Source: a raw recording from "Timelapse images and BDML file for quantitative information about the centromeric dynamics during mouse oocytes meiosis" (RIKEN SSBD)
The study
The authors examine the SUMO pathway at centromeres during meiosis in mouse oocytes, using live fluorescence imaging.

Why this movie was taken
It is one of four stage positions, one oocyte each, from one confocal session with SUMO2ga, a SUMO2 mutant that cannot be conjugated to proteins. It was presumably a control for conjugatable SUMO2, which is not included for comparison. Left: merge of chromatin (magenta) and SUMO2ga (dim green). Right: SUMO2ga alone (grey). Labels are inferred to be H2B-mCherry and mNeonGreen-SUMO2ga. There is no kinetochore channel. The field is 30 x 30 µm, smaller than the cell; 0.0853 µm per pixel. There are 15 frames over 131.7 min, 9.6 min apart except the last step (7.0 min). Time 0 is the first frame, inferred to be at the germinal-vesicle stage; time since meiotic resumption was induced is unknown and no stimulus is recorded. Each frame is a smoothed maximum projection of 10 planes 2.7 µm apart, so depth is lost. Contrast is fixed, but the SUMO2ga black level exaggerates brightness differences; fine mottling is probably noise. There is no registration or bleach correction; whole-field jumps probably reflect microscope re-centring.

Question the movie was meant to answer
Where is non-conjugatable SUMO2 relative to the chromatin, and do its distribution and the chromatin's arrangement change over time?

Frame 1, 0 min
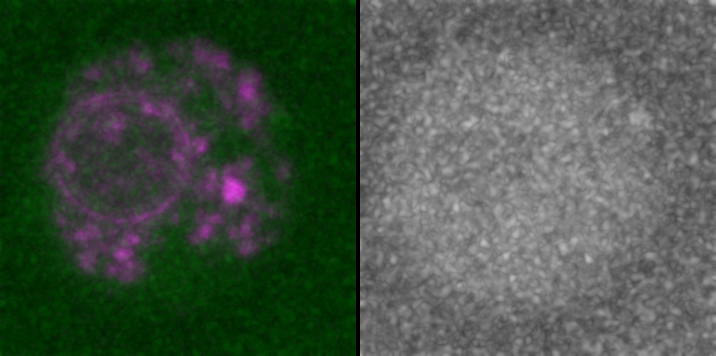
This mouse oocyte is in meiotic prophase I, with its chromosomes still spread through the large nucleus, the germinal vesicle. When meiosis resumes, rising CDK1 activity normally condenses the chromosomes into bivalents, disassembles the nucleolus and breaks down the nuclear envelope, and a spindle then gathers the bivalents. SUMO2 is normally attached to target lysines through its C-terminal diglycine, and SUMO2/3 is reported to concentrate at centromeres (PMC4616058). SUMO2ga cannot form that bond, so its location should report free SUMO2, plus any held by non-covalent binding. The test is whether it gathers on chromatin without conjugation.

The germinal vesicle still looks intact: H2B-marked chromatin fills a rounded territory about 20 µm across, although the envelope itself is unlabelled. A thin chromatin shell surrounds a sphere 11-12 µm wide, most likely the nucleolus, resembling the surrounded-nucleolus state of fully grown oocytes. Other chromatin forms clumps toward the nuclear periphery, and one very bright mass is probably a cluster of pericentromeric heterochromatin, though projection could stack separate clumps. SUMO2ga is mostly diffuse, modestly higher over the nucleus (22-23 µm wide) than in the cytoplasm, and does not trace the chromatin shell or that bright mass. This fits a mostly soluble, nucleus-enriched pool. One faint patch under 2 µm wide sits at the nuclear edge, about 1 µm outside the nearest chromatin; a single frame cannot say what holds it.

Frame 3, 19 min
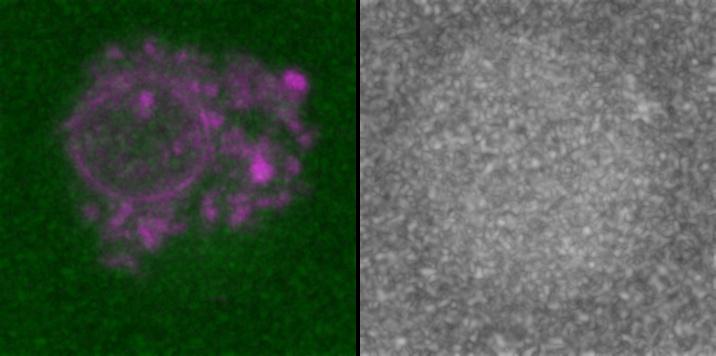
The germinal vesicle apparently remains intact while its chromatin shifts around a stable nucleolus. SUMO2ga is still higher over the nucleus than in the cytoplasm, as expected if the envelope still limits exchange of the soluble pool. The chromatin shell keeps its shape and diameter of 11-12 µm, so the nucleolus has not visibly disassembled.

The peripheral clumps rearrange: one becomes compact and bright by 9 min and stays so, while the original bright mass spreads and then partly sharpens. The chromatin outline also becomes more angular. Early condensation could contribute, but nuclear rotation or overlap in projection could too, and no separate bivalents are visible.

The SUMO2ga patch at the nuclear edge persists. It is a streak about 3 µm long at 9 min, just outside most of the chromatin, and a spot of under 2 µm at 19 min that lies over faint chromatin but beside the bright peripheral clump. In a sibling oocyte a similar patch lies outside the nuclear SUMO2ga pool, in a dent of its border, which suggests a structure on the cytoplasmic face. A microtubule-organising centre pressed against the envelope is one candidate and an aggregate another; chromatin binding is not shown.

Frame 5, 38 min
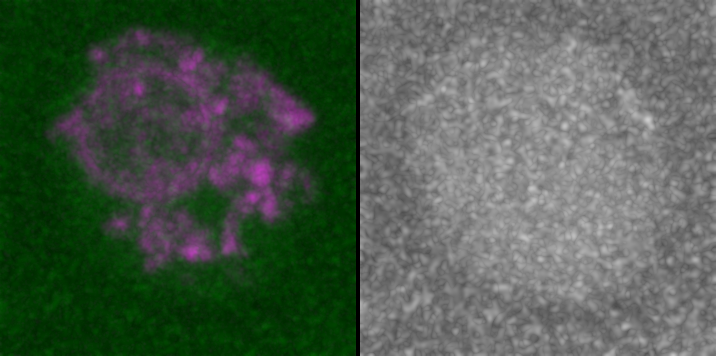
The oocyte's chromatin is beginning to condense inside a still-closed germinal vesicle. The area of dense H2B signal is unchanged through 28 min and then grows by nearly half by 38 min, while chromatin away from the nucleolus resolves into clumps and short strands around a chromatin-poor gap. The chromatin shell around the nucleolus persists at about 11-12 µm: it is a clear ring at 28 min and a thicker, blurred one at 38 min, as a small tilt or focus change would produce, so the nucleolus has not visibly come apart. The brightest mass rounds up at 28 min and is lobed again at 38 min, so condensation does not show as steady compaction of that one mass.

SUMO2ga stays higher over a rounded nuclear area, giving no sign of envelope breakdown. The patch is again a streak, 2.5-4 µm long, running along the nuclear border beside the peripheral clump. Nuclear pores, where SUMO enzymes such as the RanBP2-Ubc9 complex reside (PMC4866044), would be expected to mark the whole border rather than one stretch of it. A microtubule-organising centre fits better, because in other mouse oocytes dynein stretches these centres into ribbons along the envelope before it breaks down (PMC4501430), but no marker identifies the streak here. The brightest chromatin still gathers none.

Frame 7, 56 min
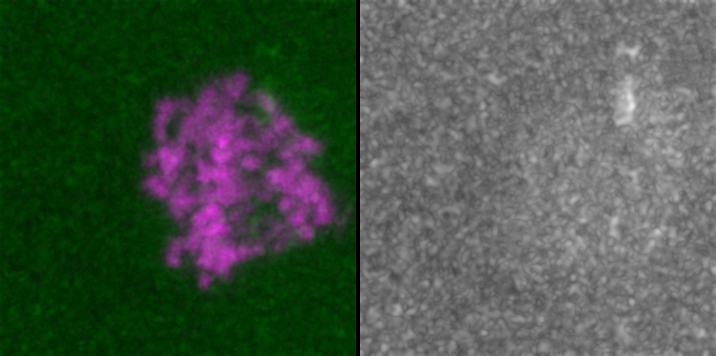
The germinal vesicle breaks down between 47 and 56 min, after a last preparatory change. At 47 min the chromatin has opened out toward the nuclear border, from roughly 20-23 to 22-26 µm across, with thin strands lying along the edge. SUMO2ga fills a sharply bounded nucleus, its excess over the cytoplasm about 1.7 times that at 38 min while the cytoplasm is unchanged. Sibling oocytes show the same brightening in the last frame before their own breakdown, at other times, so it probably belongs to the process rather than to focus; stronger import is one possibility. The nucleolar shell is still a ring but slightly smaller, about 10 µm.

By 56 min the nuclear boundary has gone and the SUMO2ga excess has fallen by about half, leaving a haze around the chromatin. The permeabilised envelope has probably let much of the soluble pool mix with the cytoplasm, typically after CDK1-driven disassembly of pores and lamina. The chromatin draws in to 16-19 µm, becoming brighter and knobbly with small loops. This fits condensing bivalents, though none can be resolved singly. The shell is gone, consistent with nucleolar disassembly.

The border streak survives and stands out more strongly at the chromatin's margin, about 7 µm long with a gap, while the diffuse pool disperses, so its SUMO2ga is probably held in place. A microtubule-organising centre stretched along the envelope could hold it, but so could envelope remnants or an aggregate. The condensed chromatin shows no matching enrichment.

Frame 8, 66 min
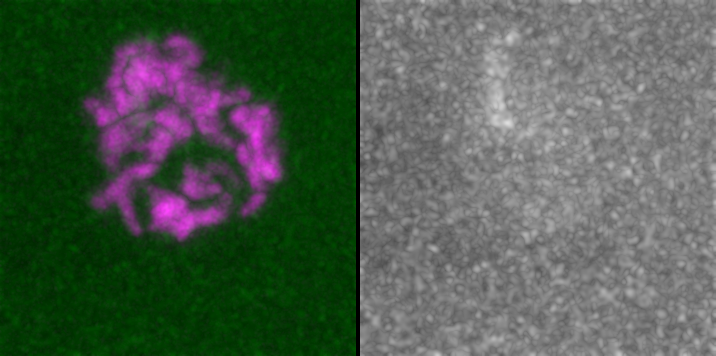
The oocyte's chromosomes are now individualising after envelope breakdown. In the 10 minutes since then, the knobbly mass has resolved into smoother, denser rods and curved strands with clear gaps, as expected when condensin compacts bivalents. Some short rods at the margin may be single bivalents, but most still overlap. Condensation is local, because the whole group still spans about 17 µm and has not gathered further.

Several strands now curve around a chromatin-poor space with a clump projected inside it. Early microtubules could be pushing chromosomes outward there, or the gap could be where the nucleolus was; without a microtubule marker neither can be favoured.

The SUMO2ga streak persists, now 8-9 µm long and more continuous, but overlies a chromosome cluster instead of the group's edge. Chromosomes and streak have moved relative to each other, or the group has rotated. The overlap does not show binding: the streak does not follow the strands, and the brightest chromatin remains unenriched. A faint haze lingers around the group.

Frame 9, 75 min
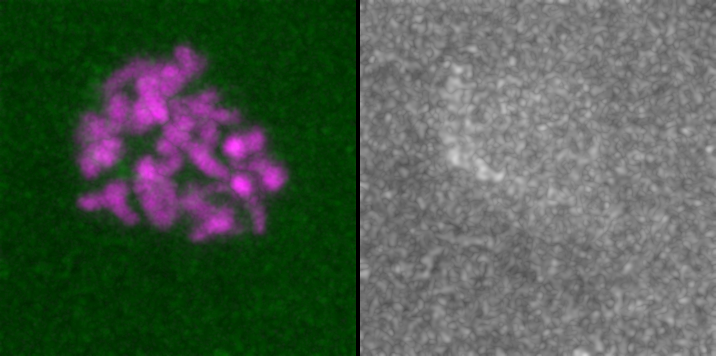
The oocyte's chromosomes keep condensing and separating while the group stays the same size. The curved strands seen at 66 min have given way to shorter, thicker rods and knobs with gaps between them. Several at the margin are probably single bivalents, although overlap prevents a count of the 20 expected in mouse. Two compact, very bright spots could be clustered pericentromeric heterochromatin or bivalents seen end-on. The group still spans about 17 µm, so condensation continues without visible gathering. The single large chromatin-poor space has broken into smaller gaps, through rearrangement or rotation, which gives no support to a stable microtubule mass there.

The SUMO2ga streak is now a fainter, patchier arc about 11 µm long that bends around one flank and into a gap between chromosomes. Its outward curve fits an envelope remnant or a stretched, fragmenting microtubule-organising centre better than a compact aggregate. It crosses one marginal cluster, but neither bright spot has matching SUMO2ga, and the haze around the group remains diffuse.

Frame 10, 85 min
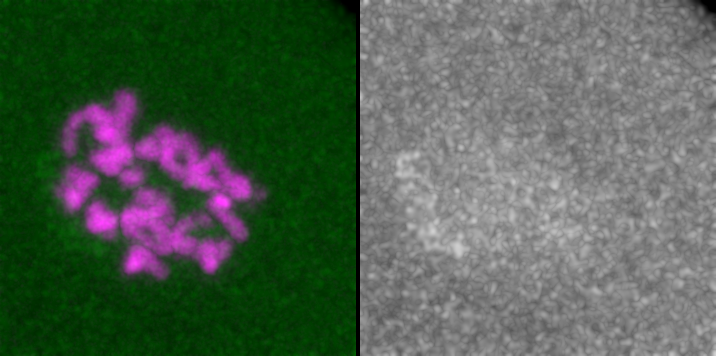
The oocyte's bivalents are now distinct as shorter, denser bodies, and the group has drawn in across one axis, from about 16.5 to 14 µm, while its long axis stays near 18-19 µm. Their edges are sharper than at 75 min. One forms a small ring, as a bivalent with two crossovers can, though overlap could imitate this. A rod on the opposite flank from the SUMO2ga arc carries a very bright tip, possibly pericentromeric heterochromatin, which lies near the ends of mouse's telocentric chromosomes. Clearer spaces run through the middle, but chromosomes are still denser there than at the rim. In other mouse oocytes early microtubules form an apolar spherical spindle, and chromosomes then travel over its surface (PMC12457643). No such arrangement is evident yet, and without a microtubule marker its start cannot be timed. The narrowing could be real gathering or a flattened group turned more edge-on.

The SUMO2ga arc, 9-10 µm long and still patchy, now lies mainly along the group's outer flank rather than reaching into a gap. The chromosome group has turned by about 15 degrees and the arc has turned with it, ending only 1-2 µm further out than a fixed attachment would place it. The arc may therefore be carried along with the group. The bright rod tip still has no matching SUMO2ga.

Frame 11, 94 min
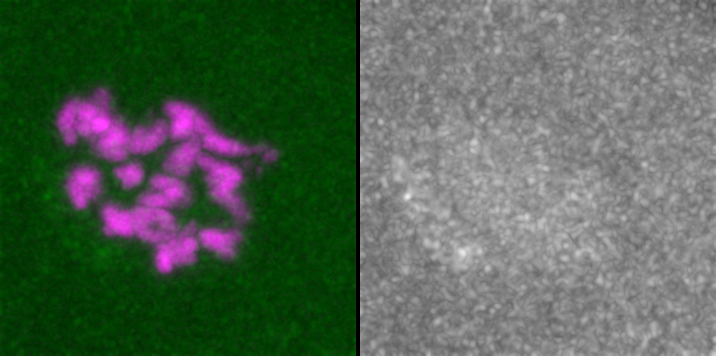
The oocyte's bivalents are separating into individual bodies while the group keeps its elongated outline, about 14 by 19-20 µm including a new outward tip. The crowded centre has opened into short rods and knobs with clear gaps, so chromosomes are being moved apart with little net gathering or spreading. Early microtubules probably drive this. Bivalents remain in the middle, but that does not rule out a ball-like spindle, because those on its near and far faces would project there.

On the flank opposite the SUMO2ga arc, one chromosome body now tapers into a thin, faint tip reaching outward. Microtubule pulling could stretch chromatin this way, though a second, out-of-focus chromosome lying end to end could look the same.

The SUMO2ga arc has faded into weak patches and two small foci about 7 µm apart, both 1-2 µm outside the nearest chromatin and still turning with the group. This favours a structure breaking up, as microtubule-organising centres do after envelope breakdown in other mouse oocytes, where KIF11 drives the fragments apart (PMC4501430), but envelope fragments remain possible. The bivalents still show no enrichment, only the faint surrounding haze.

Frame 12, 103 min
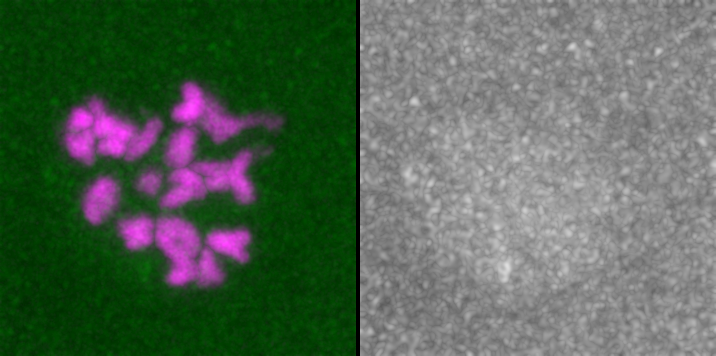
The oocyte's bivalents are still being moved apart as individual bodies, and the group begins to broaden across its short axis, from about 14.5 to 17 µm, while its long axis stays near 20 µm. Clusters on its opposite sides move away from each other and gaps widen between them, as expected if microtubules push or pull on separate chromosomes. The bivalents look smoother and blockier, and one near the flank opposite the SUMO2ga foci looks cross-shaped, as a single crossover can produce, though overlap could mimic this. A small central body dims, probably by moving in depth.

The outward chromatin tip persists and is now about 4 µm long, with a fainter one from a neighbouring body. Persistence favours stretched chromatin over a chance alignment, but what pulls it is unseen.

The SUMO2ga arc is gone except for two foci, both 1-2 µm outside the chromatin and now 11-12 µm apart, up from about 7 µm. The chromosomes barely turned in this step, so the foci have moved relative to them, probably as pieces of one structure being driven apart. This is what fragments of a microtubule-organising centre would do, although nothing marks them as such. The diffuse haze persists around the group without outlining any bivalent.

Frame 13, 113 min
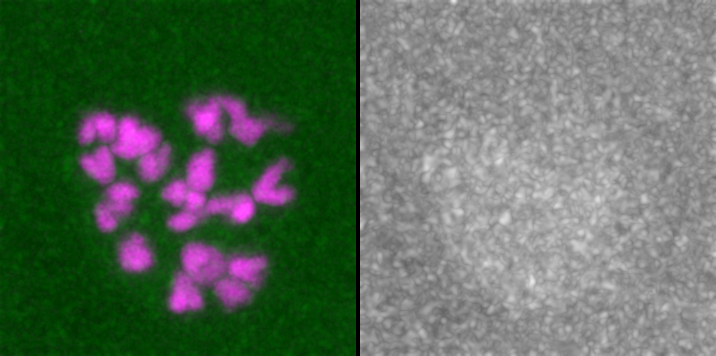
The oocyte's bivalents keep spreading, now in both directions: the short axis grows from about 17 to 18.5 µm and the long axis from about 20 to 22 µm, tip included. Chromosomes are for the first time denser toward the rim of the group than in its middle. The cross-shaped bivalent leaves its neighbouring rod and becomes V-shaped, the cluster at one end splits into smaller bodies, and gaps widen. Microtubules growing among the chromosomes probably move them outward; in other mouse oocytes they form an apolar spherical spindle with chromosomes on its surface (PMC12457643). Bivalents remain in the centre and no plate has formed. Changes in shape, such as an oval marginal body becoming two-lobed, probably come largely from turning.

The outward chromatin tip is shorter and fainter, so any stretching is easing, or the tip has tilted in depth.

Two weak SUMO2ga foci persist about 13 µm apart, near the chromatin edge, so they have separated a little further. The haze now fills a rounded region around the group, including the gaps, without outlining bivalents. This fits soluble SUMO2ga in a spindle-forming zone that excludes organelles: in other mouse oocytes mitochondria gather around the forming spindle after breakdown (PMC6959240). That zone is unmarked here.

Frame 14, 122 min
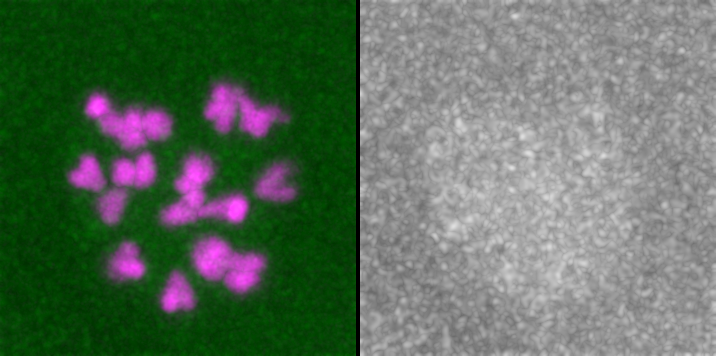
The oocyte's bivalents keep moving outward, and the group grows from about 18 to 19.5 µm across in both directions. Because the gaps widen on all sides, this looks like expansion rather than elongation along one axis, as expected if growing microtubules push chromosomes outward without established poles. A bivalent at one end pulls clear of its cluster and now tapers to a point, and a compact bright body juts from the cluster at the opposite end. Several marginal bodies are now wedge-shaped, perhaps through pulling at one end, though tilt could look the same. The V-shaped bivalent dims, probably by moving in depth. The central chain with its bright end barely moves, and no plate has formed.

The chromatin tip is now only a short stub, so any stretching has largely eased.

The well-separated pair of SUMO2ga foci is no longer recognisable. One weak patch about 1.5 µm across still stands out beside the chromosomes on the flank that carried them, but between their former positions, so it may be one focus that has shifted or a bright spot in the haze. The other has probably dispersed or left the imaged planes. The rounded haze persists without outlining bivalents, still consistent with a soluble pool.

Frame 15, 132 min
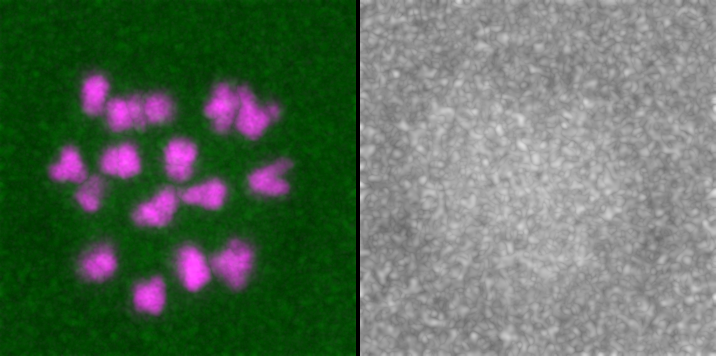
The oocyte's bivalents are now largely free of one another, and the group expands again, from about 19.5 to 20.5 µm across. The central chain, nearly still before, comes apart into three compact bodies, the jutting body leaves its cluster, and the pair at the opposite end opens. About 16-18 bodies can be told apart, approaching the 20 expected, with overlap probably hiding the rest. Bodies at one end also slide about 2 µm sideways relative to those at the other, so the group turns as it spreads. Unseen microtubules pushing on the chromosomes probably drive both. No plate has formed, which fits early prometaphase I. The chain's bright end has dimmed, probably as that bivalent tilted.

SUMO2ga remains a rounded haze through the group and its gaps, with no convincing foci and no bivalent outlined. Through condensation and individualisation, SUMO2ga has shown no visible chromatin enrichment, consistent with a largely soluble pool, although weak centromere binding could be lost in this haze.

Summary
As this mouse oocyte leaves prophase I, its chromosomes leave the germinal vesicle, condense into bivalents and spread apart. Until 47 min the nucleus keeps a soluble SUMO2ga excess, and chromatin surrounds what is probably the nucleolus; dense chromatin increases from 38 min, so condensation starts before breakdown. At 47 min the chromatin opens out to 22-26 µm and nuclear SUMO2ga peaks. By 56 min the nuclear boundary and chromatin shell have disappeared, the SUMO2ga excess has halved, and the chromatin has drawn in to 16-19 µm. This marks nuclear envelope breakdown and nucleolar disassembly, normally driven by CDK1.

From 66 to 94 min the chromatin resolves into shorter, thicker bivalents; the group keeps its length but narrows to about 14 µm by 85 min. From 103 min it broadens, reaching about 20.5 µm by 132 min, when 16-18 bodies are distinguishable. Unseen microtubules probably push them apart, and no metaphase plate forms. A SUMO2ga streak at the former nuclear border stands out around breakdown, becomes a patchy arc and then two foci that separate from 7 to 13 µm (94-113 min); only one doubtful patch remains at 122 min. A diffuse haze remains around the bivalents.

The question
The movie answers the question partly. SUMO2ga is diffuse and modestly nuclear-enriched at 0 min, peaks in the nucleus at 47 min, loses about half of that excess by 56 min, and forms a rounded haze around and between the bivalents by 132 min. It never visibly outlines chromatin: late in the movie, chromosomes and the gaps between them differ by only about a tenth of the haze, and one sibling oocyte shows no excess on chromosomes. Cytoplasmic signal also rises during the movie, so a brighter late haze is not evidence of recruitment. The one structured signal, the border streak, does not follow the chromosomes' shapes. Between 75 and 94 min it turns with the group, but its foci then move apart relative to the chromosomes (94 to 103 min).

The chromatin changes are clear: shell and clumps at 0 min, a compact mass at 56 min, separate bivalents at 85 min and dispersed ones at 132 min. Without a kinetochore marker, with weak signal and in projection, faint centromere binding cannot be excluded. Without conjugatable SUMO2, the role of conjugation remains untested here.

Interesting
1. The border streak survives loss of the soluble pool, then splits into separating foci, and similar patches appear in the three sibling oocytes. This course resembles microtubule-organising centres, which in mouse oocytes are stretched into ribbons along the envelope and fragmented further by KIF11 after breakdown (PMC4501430). The SUMO2/3 protease SENP3 lies close to γ-tubulin in oocytes (PMC4616058), so non-covalent retention there is a plausible guess. Envelope or pore remnants and an aggregate remain possible. I am confident the structure exists but only moderately that it is such a centre. Imaging with pericentrin or Cep192, Nup and lamin markers, and mutating SUMO2ga's SIM-binding surface, would test this.

2. Nuclear SUMO2ga brightens in the last frame before breakdown in all four oocytes, and afterwards a haze stays around the bivalents, most sharply rounded in one sibling. The first could be altered import, the second organelle exclusion from a spindle-forming zone or weak binding there. I am moderately confident of both signals but not of their causes. An inert fluorescent protein, a microtubule marker and FRAP would separate these possibilities.

3. One chromosome body extends a thin tip about 4 µm long at 103 min, which shrinks to a stub by 122 min. It could be chromatin stretched by microtubules and then released; confidence is low, because tilt or overlap could mimic it. Finer z-sampling with kinetochore and microtubule markers, with and without nocodazole, would test it.

